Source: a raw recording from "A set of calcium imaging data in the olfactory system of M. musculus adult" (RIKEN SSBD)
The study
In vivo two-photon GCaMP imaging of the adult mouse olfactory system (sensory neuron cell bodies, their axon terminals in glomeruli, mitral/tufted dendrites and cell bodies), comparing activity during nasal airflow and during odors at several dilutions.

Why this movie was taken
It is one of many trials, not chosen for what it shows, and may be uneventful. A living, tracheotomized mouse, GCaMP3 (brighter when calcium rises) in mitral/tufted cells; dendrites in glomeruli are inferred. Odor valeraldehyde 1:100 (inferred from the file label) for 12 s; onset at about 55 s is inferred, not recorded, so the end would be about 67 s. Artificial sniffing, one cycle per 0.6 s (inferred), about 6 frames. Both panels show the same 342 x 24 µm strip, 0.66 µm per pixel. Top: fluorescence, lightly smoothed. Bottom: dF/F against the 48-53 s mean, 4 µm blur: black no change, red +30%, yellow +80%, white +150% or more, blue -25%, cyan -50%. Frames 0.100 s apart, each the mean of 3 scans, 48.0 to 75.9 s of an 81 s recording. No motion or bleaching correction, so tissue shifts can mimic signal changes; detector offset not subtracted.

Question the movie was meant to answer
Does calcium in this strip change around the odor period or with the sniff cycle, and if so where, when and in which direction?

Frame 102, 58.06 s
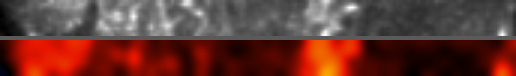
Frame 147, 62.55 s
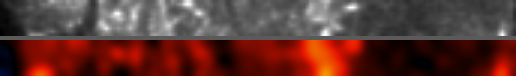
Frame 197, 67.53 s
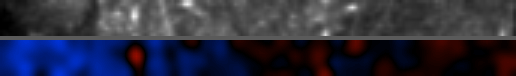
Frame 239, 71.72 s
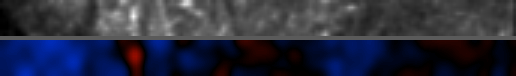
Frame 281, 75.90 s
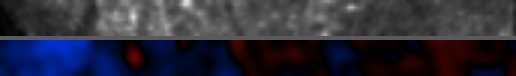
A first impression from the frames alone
Darkening at the tissue border starts during the odor, several seconds before the post-odor undershoot. Seen: the outermost rim beside the edge patch is below its own mean at 61.55-66.33 s and the deficit seems to widen, while the patch beside it is still excited; after offset the deficit covers the whole patch. The undershoot may therefore be the unmasking of a slow process already under way during odor. If that process spreads under the patch, part of the apparent fading of the edge patch's sustained calcium would be a falling baseline, with the nearly constant sniff swing left intact. Inference: candidates are surround inhibition, slow drift at the border, or an odor-evoked rise in blood volume that absorbs fluorescence. The rim is dim, and the detector offset is not subtracted, so its dF/F is fragile.

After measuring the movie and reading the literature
Dim tissue edge darkens during odor, cause unsettled
In four trials from one field of mouse olfactory bulb, the dim rim beside an odor-activated patch fades faster than the patch, and dips slightly below its starting brightness in two; the tissue shifts by about half a micrometre at the same time, which explains part of this but not all.

Not testable here: axial movement, vessel size and a calcium-insensitive marker. Against the explanation I favour, in-plane movement fails to account for the dip in movie 25.

The edge patch, probably a glomerulus at the border of labelled tissue (inferred), brightens at odor onset, swings with the sniff, fades over 12 s and falls below baseline afterwards. The first reader saw the faint rim outside it go below baseline before odor end.

In the main movie this is there but small: -2.1 then -3.1 % in the outermost columns while the patch is about +20 %. It is present without the 4 um blur, and subtracting display black enlarges it. The rim holds little light above black, and pre-odor cycles there already vary from -3.5 to +1.7 %. A clear dip occurs in 2 of 4 movies (main, 25), is marginal in 24 and absent in 22. Faster loss at the rim than in the patch occurs in 4 of 4.

Tissue moves away from the border during odor in 4 of 4, by 0.68-1.17 px late in odor. Controls show that registration reads known shifts correctly and is not fooled by the odor brightness change. Movement alone predicts -1.5 to -2.8 % in the outer columns of the main movie, half or more of... the dip at 5-9 px and somewhat under half at 1-5 px. Correction leaves -1.8+-1.7 and -1.3+-0.5 % there, lifts 22 to zero or above, and leaves about -2 % in dark outer columns of 25.

Other results limit the movement account. Main and 22 shift equally, but only main dips. Correction enlarged three to four times does not restore the rim to patch level and overcorrects 25 after odor. Rim brightness tracks shift (r about -0.97) but tracks patch fading equally well, so correlation decides nothing. Sniff coupling suggests loss of patch light in 24 and 25 but an additive loss in main and 22.

The shift is non-rigid and slow, like the rat bulb's blood-flow rise, and vascular occlusion and deformation are known in cortex. That link is inference: no vessel was measured, and far-right tissue brightens rather than dims in 4 of 4.

Whether the post-odor undershoot is an unmasked process already under the patch cannot be told; no measurement here isolates it. The record has no paper text, and the paper was not found. The claim kept is narrow: in four trials of one field, fixed columns at a moving tissue edge mix movement, fading patch light and a small unexplained dimming.

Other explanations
1. Odor-evoked blood volume (absorption, or vessels deforming tissue). For: displacement is slow, starts with odor and is non-rigid (about 1 px left and centre, near 0-0.4 px far right); rat bulb flow rises 1-3 s after nerve stimulation starts and peaks near its end; occlusion and deformation are described in cortex. Against: far-right tissue is brighter, +2 to +13 % late in odor, in 4 of 4; shift does not fully recover in 24 and keeps growing to 2.7 px in 25; no vessel measured. About 30 % as a contributor.
2. Surround inhibition at the rim. For: in main and 22 the corrected mean ratio falls more than the swing ratio, an additive loss. Against: the rim's early fractional response is like the patch's (main 51-53 % against 69-75 %, display black subtracted), so it is mostly patch light; movie 25's dip includes nearly unlit columns. About 8 %.
3. Slow dimming of out-of-focus light or black-level drift in dark columns. For: 25's dip lies where F0 is only about 0.02 display units, and 24's marginal one at 0.017. Against: starts during odor; not seen far right. About 25 % as a contributor.
4. Missing offset subtraction as sole cause: rejected, the dip enlarges.
5. Unmasking (the post-odor undershoot already running under the patch): no test here isolates it. The patch is +15 to +19 % after correction until odor end, then drops below baseline within about 1 s. After odor, rim and patch undershoots are broadly similar fractions (19-41 % in three movies, display black subtracted). About 12 %.

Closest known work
Nearest: PMC12119086 (opened, passages), two-photon GFP imaging in mouse cortex. Same: slow fluorescence changes from vessel occlusion, and local deformation near vessels, without calcium. Differs: cortex, vessels measured; here olfactory bulb, GCaMP3, no vessel or inert marker. Left as new: only a description of an odor-timed, non-rigid shift of about 0.5 um beside an active patch, n = 4 trials of one field, cause unknown.
PMC10717392 (opened, passages): rat bulb blood flow during nerve stimulation. Same: slow rise and decay. Differs: flow, not displacement or fluorescence.
PMC5719977 (opened, passages): mitral cells adapt to continuous odor, Thy1-GCaMP3. Same: fading during odor. Differs: cell bodies; no border effect in passages read.
PMC11908152 (opened, passages): suppressed and excited mitral/tufted glomeruli. Differs: concentration dependence.
PMC9518861 (abstract only): motion-induced fluorescence artefacts.

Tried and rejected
Display blur as cause: rejected, dip present in gray without the 4 um blur. Frame averaging: a mean of 3 scans cannot create a trend over seconds (inference). Excerpting: drift before 48 s or after 75.9 s and outside the 24 um strip cannot be judged. Duplicate frames: none; saturated gray pixels under 0.05 %, black-clipped about 0.1 %. Registration fooled by brightness: rejected by control. In-plane shift as whole cause: rejected. My first check of 24 and 25 used columns from 24 px inward as the rim and missed the outer dip in 25; corrected in checks. First registration run failed. Sniff coupling as an additive/multiplicative test: mixed. Corrected swing ratio 55.3-58 to 64.5-66.8 s: main 0.22 to 0.19 (0.26 pre-odor), 22 0.20 to 0.15, 24 0.36 to 0.24, 25 0.31 to 0.13; mean ratio 0.18 to -0.01, 0.21 to 0.08, 0.36 to 0.25, 0.27 to 0.16.

